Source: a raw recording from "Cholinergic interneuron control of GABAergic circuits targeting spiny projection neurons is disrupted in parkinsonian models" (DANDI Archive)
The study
In mouse brain slices, the authors examine how striatal cholinergic interneurons, which release acetylcholine, control GABAergic circuits onto spiny projection neurons, comparing healthy mice with Parkinson's disease models.

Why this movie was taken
It is one of many repeated trials, across fields, slices and mice of control and model groups, imaging electrically evoked acetylcholine release; it was not chosen for what it shows. This is control mouse 1, slice 1, field 2, trial 1 (male C57BL/6, 280 µm sagittal slice). Two-photon imaging of striatum shows GRAB-ACh3.0, a membrane sensor that brightens on binding extracellular acetylcholine. Left: fluorescence, fixed contrast. Right: dF/F against the 3 s before the pulse, black -20%, white +150%. The field is a 50 µm disc (0.13 µm raw pixels, enlarged 3x); corners and central dot are unscanned. 240 frames, about 51 ms apart, cover 0 to 12.28 s. One electrical pulse is logged at 4.95 s, from a bipolar electrode outside the field. Frames are smoothed over time (1-2-1) and space, more heavily on the right; fine flicker is photon noise. Motion and bleaching are uncorrected; the clip omits the recording's first frame and its end. No cells or structures are labelled.

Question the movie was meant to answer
Does sensor fluorescence change around a single pulse in a control slice, and if so when, where and for how long?

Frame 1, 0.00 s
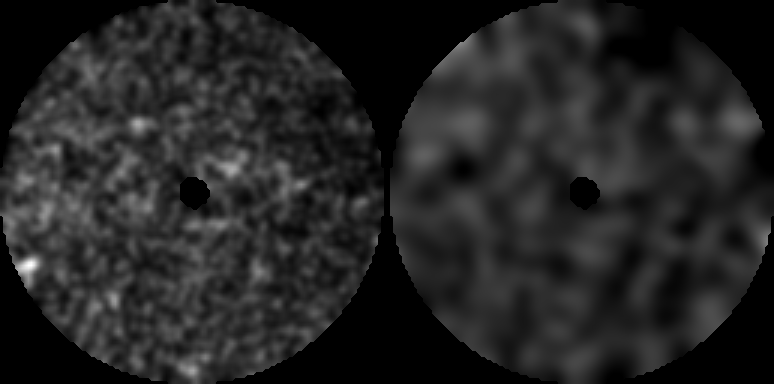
This patch of striatal neuropil is at rest, with no field-wide acetylcholine transient, about 5 s before the pulse. Cholinergic interneurons are only about 1-2% of striatal neurons (PMC5993868), but from other work their axons branch densely and many fire spontaneously in slices. Their varicosities release acetylcholine, which acts on nicotinic receptors, including those on GABAergic interneurons and dopamine axons, and on muscarinic receptors on spiny projection neurons and on the cholinergic terminals themselves. Acetylcholinesterase then breaks it down quickly.

GRAB-ACh3.0, built on a muscarinic receptor, reports acetylcholine reaching the membranes that carry it, so its signal shows where transmitter is sensed rather than which axon released it. The electrical pulse should excite local cholinergic axons directly, and perhaps other fibres too, testing how much this healthy tissue releases and how fast it clears.

For now the sensor is dim and uneven, probably because membrane density and expression vary, and the small bright spot at the field's edge cannot be assigned to a cell. Averaged over the field, dF/F sits about 8% above the reference level, perhaps because the sensor is still little bleached at the start of imaging, although a slightly higher acetylcholine tone would look the same. Its faint patches are no stronger than expected from photon noise. Because dF/F is relative, steady acetylcholine tone could be present but hidden.

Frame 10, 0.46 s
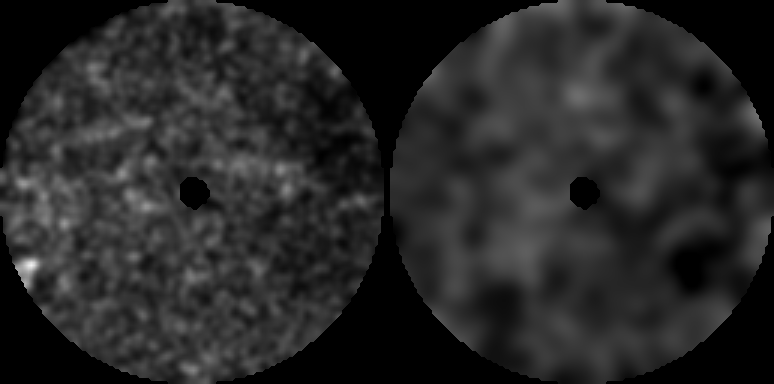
A small rise in sensor signal appears in the resting striatal patch. Averaged over the field, dF/F climbs from about 7% at 0.31 s to about 11-12% at 0.41-0.46 s, several times the usual fluctuation of the average, although no single place in the field stands clear of photon noise. The rise is broad and uneven, larger around the centre and to one side of it than in the opposite quarter. Spontaneously firing cholinergic interneurons, a few of them discharging close together, could produce it. A change in laser power should brighten the field more evenly and so fits less well, but focus drift is not excluded, and no stimulus or recording here identifies a firing cell. It is small, about 4-5 percentage points.

The raw sensor pattern is more informative about anatomy. The edge spot and short streaks near the centre keep their places, so they are probably sensor-rich membrane, perhaps neurites, rather than release sites. A dimmer zone toward one edge also persists, consistent with little sensor membrane there, perhaps a cell body or fibre bundle; its low baseline makes dF/F there especially noisy.

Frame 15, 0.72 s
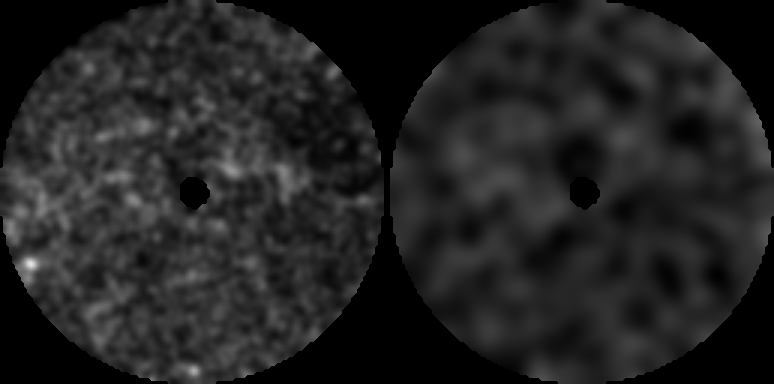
The striatal patch settles again: the small, broad rise of 0.46 s holds until about 0.57 s and then fades, with average dF/F falling from about 12% to 5% by 0.72 s. It lasted some five or six frames across much of the field, so photon noise alone is an unlikely source. A brief spontaneous release, smaller than a tenth of the local signal and soon cleared by acetylcholinesterase and diffusion, fits its fast onset and quick decay. A slow wobble in focus or laser output cannot be ruled out from one event. It does not build into anything larger, and the weak patches left behind change position from frame to frame, as noise would.

The short streaks near the centre, the bright edge spot and the sensor-poor zone all keep their places, which supports their being fixed tissue structure and argues against any large sideways movement. The dark dF/F patch that appears beside the centre is brief, so it is not evidence of a local fall in acetylcholine.

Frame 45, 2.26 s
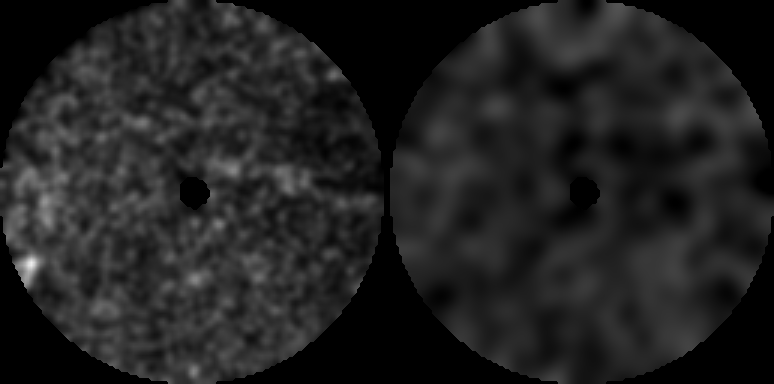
The striatal patch is still at rest, and no acetylcholine transient stands out over this second and a half. A small dF/F rise at the field's edge at 0.98 s is gone a quarter second later, and the other faint patches neither grow, spread nor return in place. A dip in the sensor-poor zone lasts about half a second and then breaks up. With so little baseline signal there, noise or a small focus change is likelier than a fall in acetylcholine.

Beneath this the average sensor signal sinks slowly, from about 8% above the reference level at the start of imaging to about 2-3% now. Loss of fluorescent sensor to bleaching is the simplest reading, because the fall is gradual and slows with time. A slow decline in acetylcholine tone would look the same, so resting tone cannot be read from this trace. Any spontaneous cholinergic firing in this stretch is too weak, too sparse or too steady to show.

The streaks beside the centre persist and partly line up along the border of the sensor-poor zone, perhaps as a neurite or the membrane edge of an unlabelled cell body or fibre bundle.

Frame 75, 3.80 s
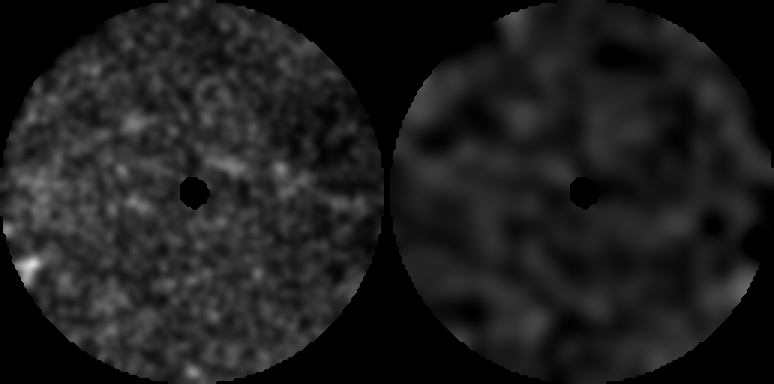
The striatal patch is still at rest about 1.1 s before the pulse, with no acetylcholine transient. A faint dF/F band to one side of the centre at 3.03 s has broken up a quarter second later. The small rises at the field's rim at 3.80 s are new, seen in a single sampled frame and no stronger than earlier flicker, so they do not count as release unless they persist.

From other work, slicing removes much of the cortical and thalamic drive that helps synchronise cholinergic interneurons, and those that keep firing do so largely independently. Scattered release, quickly broken down by acetylcholinesterase, would probably average into a steady tone that dF/F cannot show. Silent local axons would look the same.

The streaks beside the centre, the edge spot and the sensor-poor zone hold their places, so the tissue is stable enough that a later sustained, field-wide rise could not easily be put down to drift.

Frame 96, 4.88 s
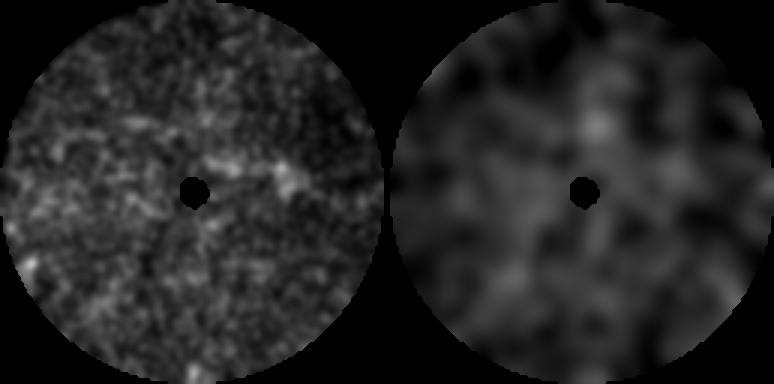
Acetylcholine is probably starting to reach the sensor. Until 4.83 s the striatal patch stays at rest, and the rim rises seen at 3.80 s do not persist, so they were not release. At 4.88 s dF/F is up across much of the central neuropil, lifting the field average by about 10 percentage points in one frame, roughly ten times its usual step, so photon noise is not the cause. The raw sensor signal brightens along the streaks near the centre too.

This frame precedes the logged pulse by about 70 ms, but temporal smoothing mixes in the next frame, whose scan probably includes the pulse. The likeliest reading is therefore the leading edge of evoked release, with cholinergic axons driven to fire and their varicosities releasing together. Spontaneous release remains possible until the rise is seen to grow.

The rise is about 20% around the centre and close to zero at the rim. That smooth gradient probably reflects when each part of the field was scanned relative to the pulse, with the rim visited first, rather than where release began. The small brightest spot near the centre is therefore not yet a release site.

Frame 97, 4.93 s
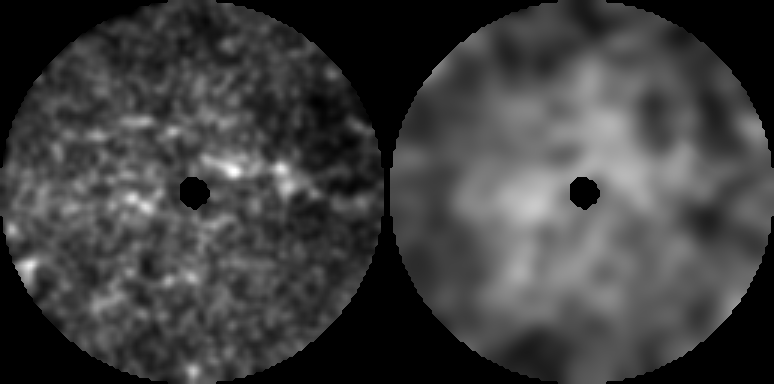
Acetylcholine is now reaching sensor membrane across most of the striatal patch, so the rise at 4.88 s has grown as evoked release would, and a passing fluctuation is now unlikely. Within one 51 ms frame, dF/F climbs from slightly above baseline to roughly half above it through much of the central neuropil, and to about double at its brightest. The streaks brighten in place, which argues against drift.

The pulse probably made many cholinergic axons fire together, so that varicosities too dense to resolve released at once and their acetylcholine clouds merged. The strongest signal now lies on both sides of the centre, so the earlier spot was not a unique source.

The rim lags, but the pulse falls about when this frame was scanned, so scan order could create that gradient without any spread of transmitter. The sensor-poor zone stays patchy, probably because it carries little sensor membrane, so weak release there cannot be inferred.

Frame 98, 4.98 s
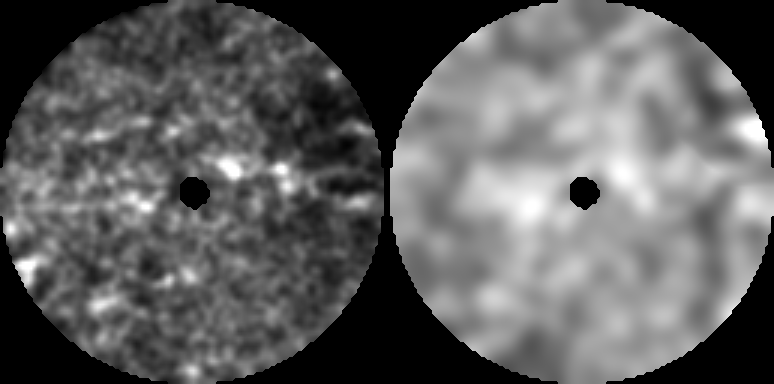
Released acetylcholine is now sensed across nearly the whole striatal patch, and the sensor signal is still climbing about 30 ms after the logged pulse. dF/F rises from roughly half to about 80-90% above baseline through much of the neuropil, reaching the top of the display range (150%) beside the centre. The strongest patches on both sides of the centre persist from 4.93 s, so they are probably real local differences in release, clearance or responsive sensor membrane.

The rim has largely caught up within one frame. Acetylcholine diffusing outward through neuropil, with acetylcholinesterase breaking it down, would probably need longer to cross that distance. Near-synchronous release from varicosities throughout the field, with scan order creating the earlier lag, fits better.

The streaks brighten in place, so drift remains unlikely. Very high dF/F at the edge of the sensor-poor zone is doubtful, because low baseline there exaggerates small changes. Temporal smoothing blurs the exact onset, and no clearance is visible yet.

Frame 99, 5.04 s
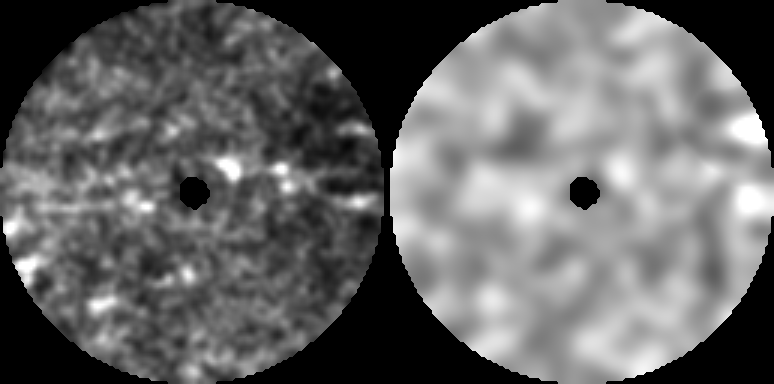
The response is at its highest so far: about 90 ms after the pulse, sensor signal averages roughly 95% above baseline. It is already easing slightly near the centre while the rim catches up, so the neuropil now responds nearly evenly, mostly at 80-105% dF/F. The fast phase took two or three displayed frames, and temporal smoothing stretches that, so the underlying rise probably took little more than one scan, as expected from one synchronous volley of cholinergic axons.

Acetylcholinesterase and diffusion are probably already removing free transmitter, but sensor unbinding takes time, so high occupancy need not mean that release continues.

Several persistent peaks overlie sensor-rich streaks or spots, including one strengthening away from the centre. These may simply have more responsive membrane relative to background, so they need not be release sites. Two peaks at the edge of the sensor-poor zone persist and match raw streaks, so some response there now looks real, though its size remains uncertain.

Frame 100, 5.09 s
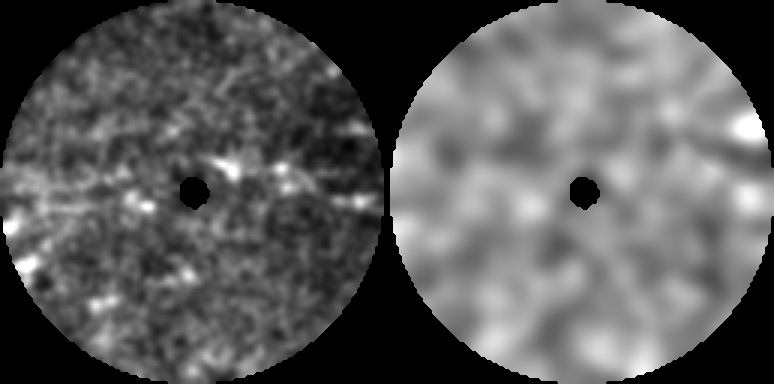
The response has passed its peak: about 140 ms after the pulse, sensor occupancy is falling, so acetylcholine removal now outpaces any remaining release. The field average drops from about 95% to 80% dF/F, a step many times the usual fluctuation of the average, and most neuropil now sits at about 65-90%, including lower values around the centre and in both peaks beside it.

A short volley of release, then breakdown by acetylcholinesterase and diffusion, fits best. The visible decline probably lags free acetylcholine because unbinding from the sensor takes time. Bleaching is unlikely to act this fast, and the streaks hold their places.

The rim now stands slightly above the centre, the reverse of the onset. If the rim is scanned first in each frame, it is simply caught a few tens of milliseconds earlier on the falling curve, so slower clearance there need not be assumed. A weaker patch near the centre persists from 5.04 s at about half above baseline, perhaps with sparser release or less responsive membrane.

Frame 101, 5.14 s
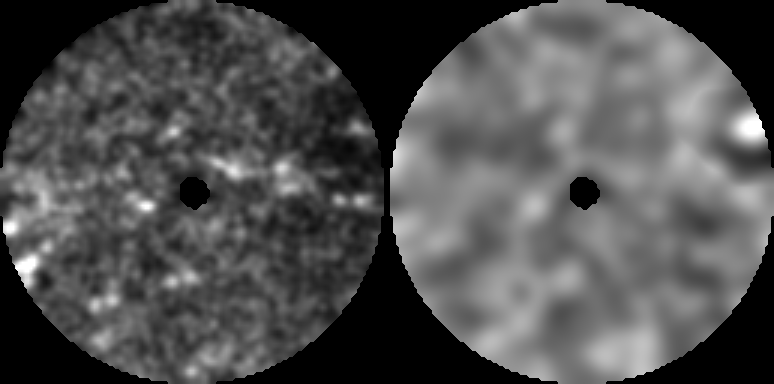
Acetylcholine clearance continues: sensor occupancy falls for a second step in a row, about 190 ms after the pulse. The field average drops from about 80% to 65% dF/F, with much of the neuropil now at about 50-75%, and much of the rim that had held up falls too. The loss is slower than the rise but already substantial, with no sign of a second wave of release.

The fall is broad rather than a front moving inward. That fits removal throughout the neuropil, by acetylcholinesterase and by short-range dilution away from each varicosity; modelling from other work gives diffusion a large share (PMC8878708). Release probably extends beyond the imaged disc, so its edges are not borders across which transmitter escapes. Because unbinding takes time, free transmitter has probably fallen further than the signal.

The peak on one side of the centre dims but stays in place, and the weaker patch near the centre also persists, which supports fixed local differences. At the edge of the sensor-poor zone one peak stays near the top of the scale while the other fades, so sizes there remain unreliable.

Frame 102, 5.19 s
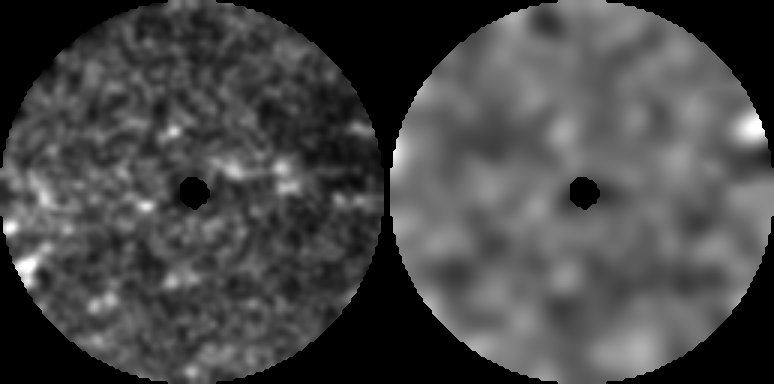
Acetylcholine clearance continues: sensor occupancy falls for a third step, about 240 ms after the pulse. Much of the neuropil slips from roughly 50-70% to about 40-60% dF/F, so the patch has lost close to half its crest in some 150 ms, whereas the rise took only two or three frames. No region rebrightens as a second release would make it.

This step looks somewhat smaller than the last, as expected if the loss slows as bound sensor runs down. Acetylcholinesterase and diffusion probably set much of the pace, but slow unbinding from the sensor would give a similar tail, so this is not the lifetime of free acetylcholine.

The fall is again broad, and the stronger patch near the rim away from the sensor-poor zone dims in place. The off-scale peak in that zone stays bright, but low baseline makes slower local clearance there doubtful. The darkening beside the unscanned centre is too local and brief to interpret.

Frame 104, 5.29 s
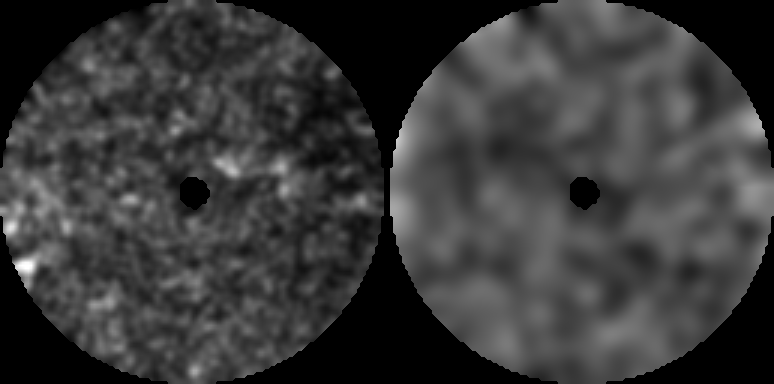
Acetylcholine clearance is well advanced: about 340 ms after the pulse, most neuropil has slipped from roughly 40-60% to about 25-45% dF/F over two more falling frames. The sensor signal has lost more than half its crest in about 250 ms but is still above rest. No second wave of release appears. From other work, muscarinic autoreceptors on cholinergic terminals can restrain further release, but a single pulse may simply trigger one volley, and this trial cannot separate the two.

The streaks dim in place as bound acetylcholine leaves the sensor, so the fall is not drift. The stronger patch near the rim merges into its surroundings, and the off-scale peak in the sensor-poor zone finally drops into range, which weakens any case for lasting local release or failed clearance there. One part of the rim stays somewhat higher.

The weak area beside the unscanned centre, which I called brief, has lasted three frames, though its cause remains unclear.

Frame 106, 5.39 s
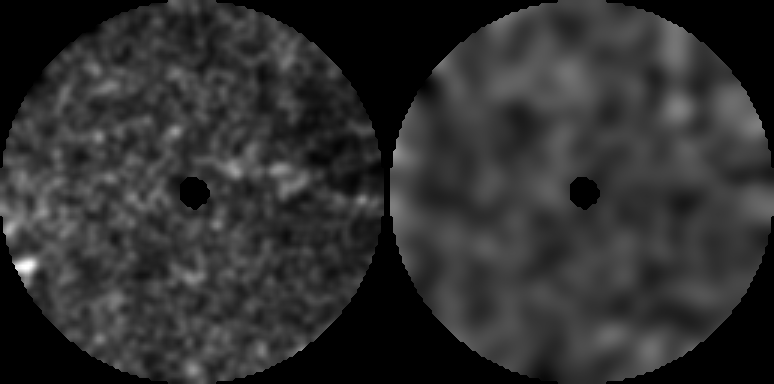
Acetylcholine is still being cleared, and the sensor is now approaching rest: about 440 ms after the pulse, most neuropil has slipped from roughly 25-45% to about 15-30% dF/F over two more frames. Each step is now smaller than the early ones, giving the slowing tail expected as bound sensor runs down. How much of this tail is free acetylcholine and how much is sensor unbinding cannot be separated here. In striatal slices imaged with the same sensor, a drug that blocks acetylcholinesterase lengthens the decay (PMC13449880), so clearance of free transmitter probably contributes, and unbinding cannot be slower than the fall itself.

The part of the rim that had stayed higher now dims too, so that lag was not sustained release. The weak area beside the unscanned centre blends into its surroundings, as a local difference in response size would when the whole response shrinks, though noise could do the same. One small spot in the sensor-poor zone brightens at 5.34 s and then eases; with so little baseline signal there, it is not evidence of new release.

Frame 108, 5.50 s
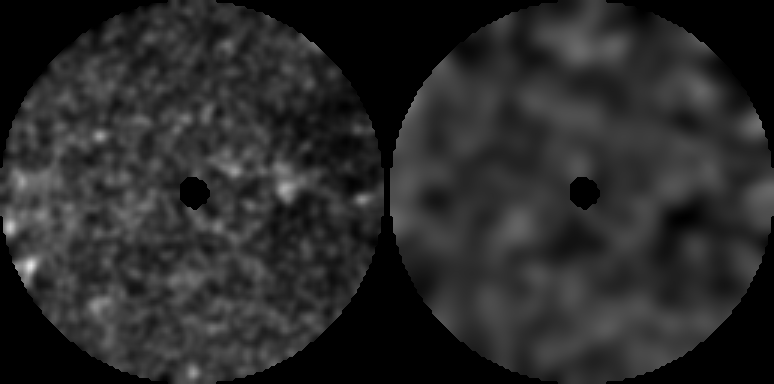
Acetylcholine clearance is well past its main phase: about 550 ms after the pulse, most neuropil has slipped from roughly 15-30% to about 5-25% dF/F. The field average, near 15%, is still falling by about 4 percentage points per frame, several times its own fluctuation, so roughly a sixth of the crest remains and is still being lost. No second wave of release appears, and the small spot in the sensor-poor zone fades by 5.45 s, which supports reading it as noise.

At single places the remaining signal breaks into weak, shifting patches instead of keeping the pattern of the earlier peaks, as expected when noise rivals residual occupancy. A patch just beyond the streaks darkens over three frames to below baseline. From other work, cholinergic interneurons can pause after a synchronous volley, which would lower resting tone, but a pause should lower the signal broadly. This spot is small and adjacent frames share data, so noise or slight focus change is likelier.

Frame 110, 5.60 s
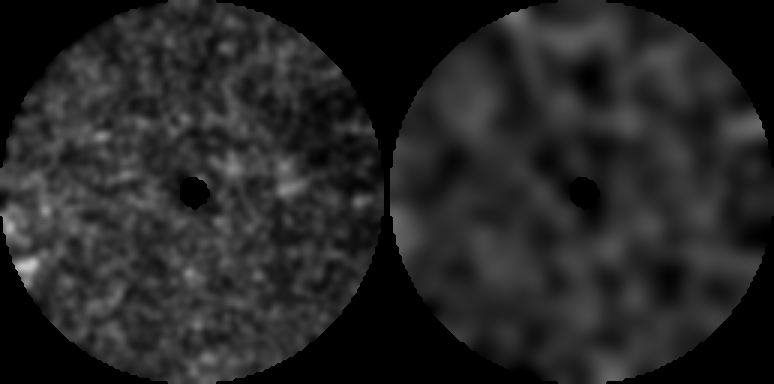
The striatal patch is approaching rest: about 650 ms after the pulse, most neuropil has eased from roughly 5-25% to about 0-20% dF/F. The field average is still about 9%, roughly 11 percentage points above its level just before the pulse, so about a tenth of the crest remains. It fell by less than 2 points in the last frame, so the tail is flattening. Remaining free acetylcholine, unbinding from the sensor or both could account for it.

The below-baseline patch beyond the streaks weakens at 5.55 s and is gone by 5.60 s, which supports noise rather than a local drop in acetylcholine. Other dark patches appear elsewhere, including beside the unscanned centre, without a field-wide undershoot, so there is no sign yet of resting tone falling during a cholinergic pause.

One rim spot bordering the sensor-poor zone stays modestly bright across all three frames. Low baseline and shared data between frames make lingering acetylcholine there doubtful. The streaks dim in place, and no second wave of release appears.

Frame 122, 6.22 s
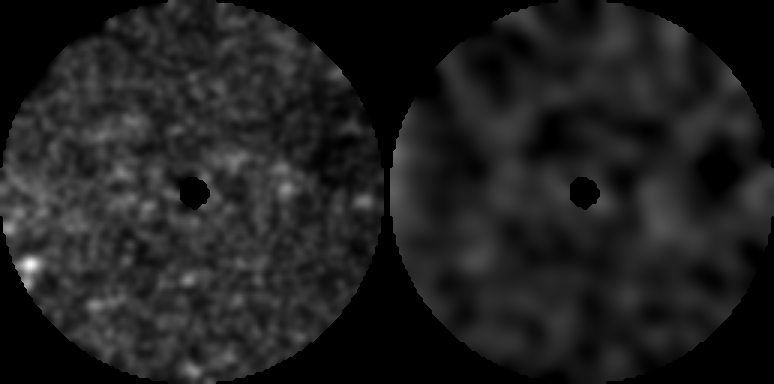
The evoked acetylcholine signal leaves a small, field-wide tail before the striatal patch comes close to rest. Average dF/F eases to about 6% by 5.75 s, stays there for about 0.3 s, and then drops to about 2% by 6.22 s, 1.27 s after the pulse. Relative to the level just before the pulse, the shelf is about 7-8% of the crest and the final value about 3%. The bulk of the signal was therefore gone within 0.6-0.7 s, but a weak remainder lasted at least 1.1-1.2 s. Slowly cleared acetylcholine, sensor unbinding or a little further release could each hold up the shelf, and one trial cannot choose between them.

No clear second wave of release appears. The field as a whole does not sink below its pre-pulse level, so a cholinergic pause is not evident, though a small dip in tone could be hidden under the tail.

The bright rim spot beside the sensor-poor zone does not hold its place, which weakens the case for lingering acetylcholine there. A brighter patch in that zone at 5.91 s and a dark one at 6.22 s are equally brief, as expected where little sensor makes dF/F unstable. The streaks and edge spot remain, without obvious displacement.

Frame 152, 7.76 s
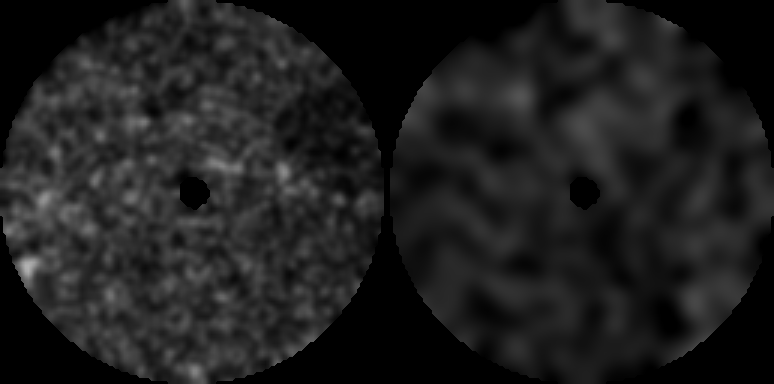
The striatal patch comes fully to rest between about 1.3 and 2.8 s after the pulse, with no late acetylcholine release and no sustained fall below the pre-pulse level. Average dF/F eases from about 2-3% to around zero by 7 s and then wavers within a few percent, too small to separate the last of the tail from slow sensor bleaching. The brighter rim patch near the sensor-poor zone at 6.47 s and the dark patches beside the unscanned centre at 6.73 and 7.24 s are all gone a quarter second later, so they are no more than flicker.

One pulse therefore produced a single self-limited transient here, without a visible rebound. In other work, cholinergic pauses often last only a few hundred milliseconds, so a brief one could have been hidden under the transient's tail; this quiet stretch argues only against a large, long-lasting change in tone. Whether the terminals have regained full release capacity cannot be known without a second pulse.

The streaks and edge spot keep their places, although the spot looks weaker at 7.76 s, perhaps from noise or a slight focus change.

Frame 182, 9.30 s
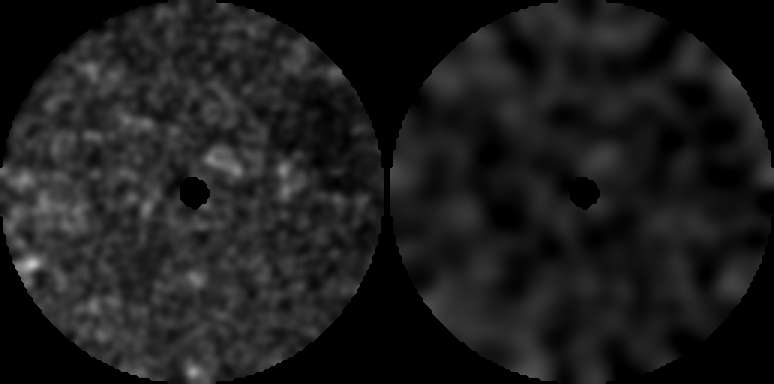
The striatal patch remains at rest from about 2.8 to 4.35 s after the pulse, with no late or spontaneous acetylcholine transient. dF/F stays near the pre-pulse level, and its faint patches change place between sampled moments. The last two moments show somewhat more dark patches, but they are scattered and differ from one to the next, so noise, slight bleaching or focus change is likelier than a fall in cholinergic tone.

The sensor-rich membrane beside the centre looks broader and brighter at 9.30 s, with a weak dF/F rise over it. Release from a few nearby varicosities could do this, but it is one sampled moment and no stronger than earlier flicker, so it would have to persist to count.

The edge spot is bright again from 8.02 s onward, so its weakening at 7.76 s was probably noise or a brief focus change rather than lasting loss of sensor signal.

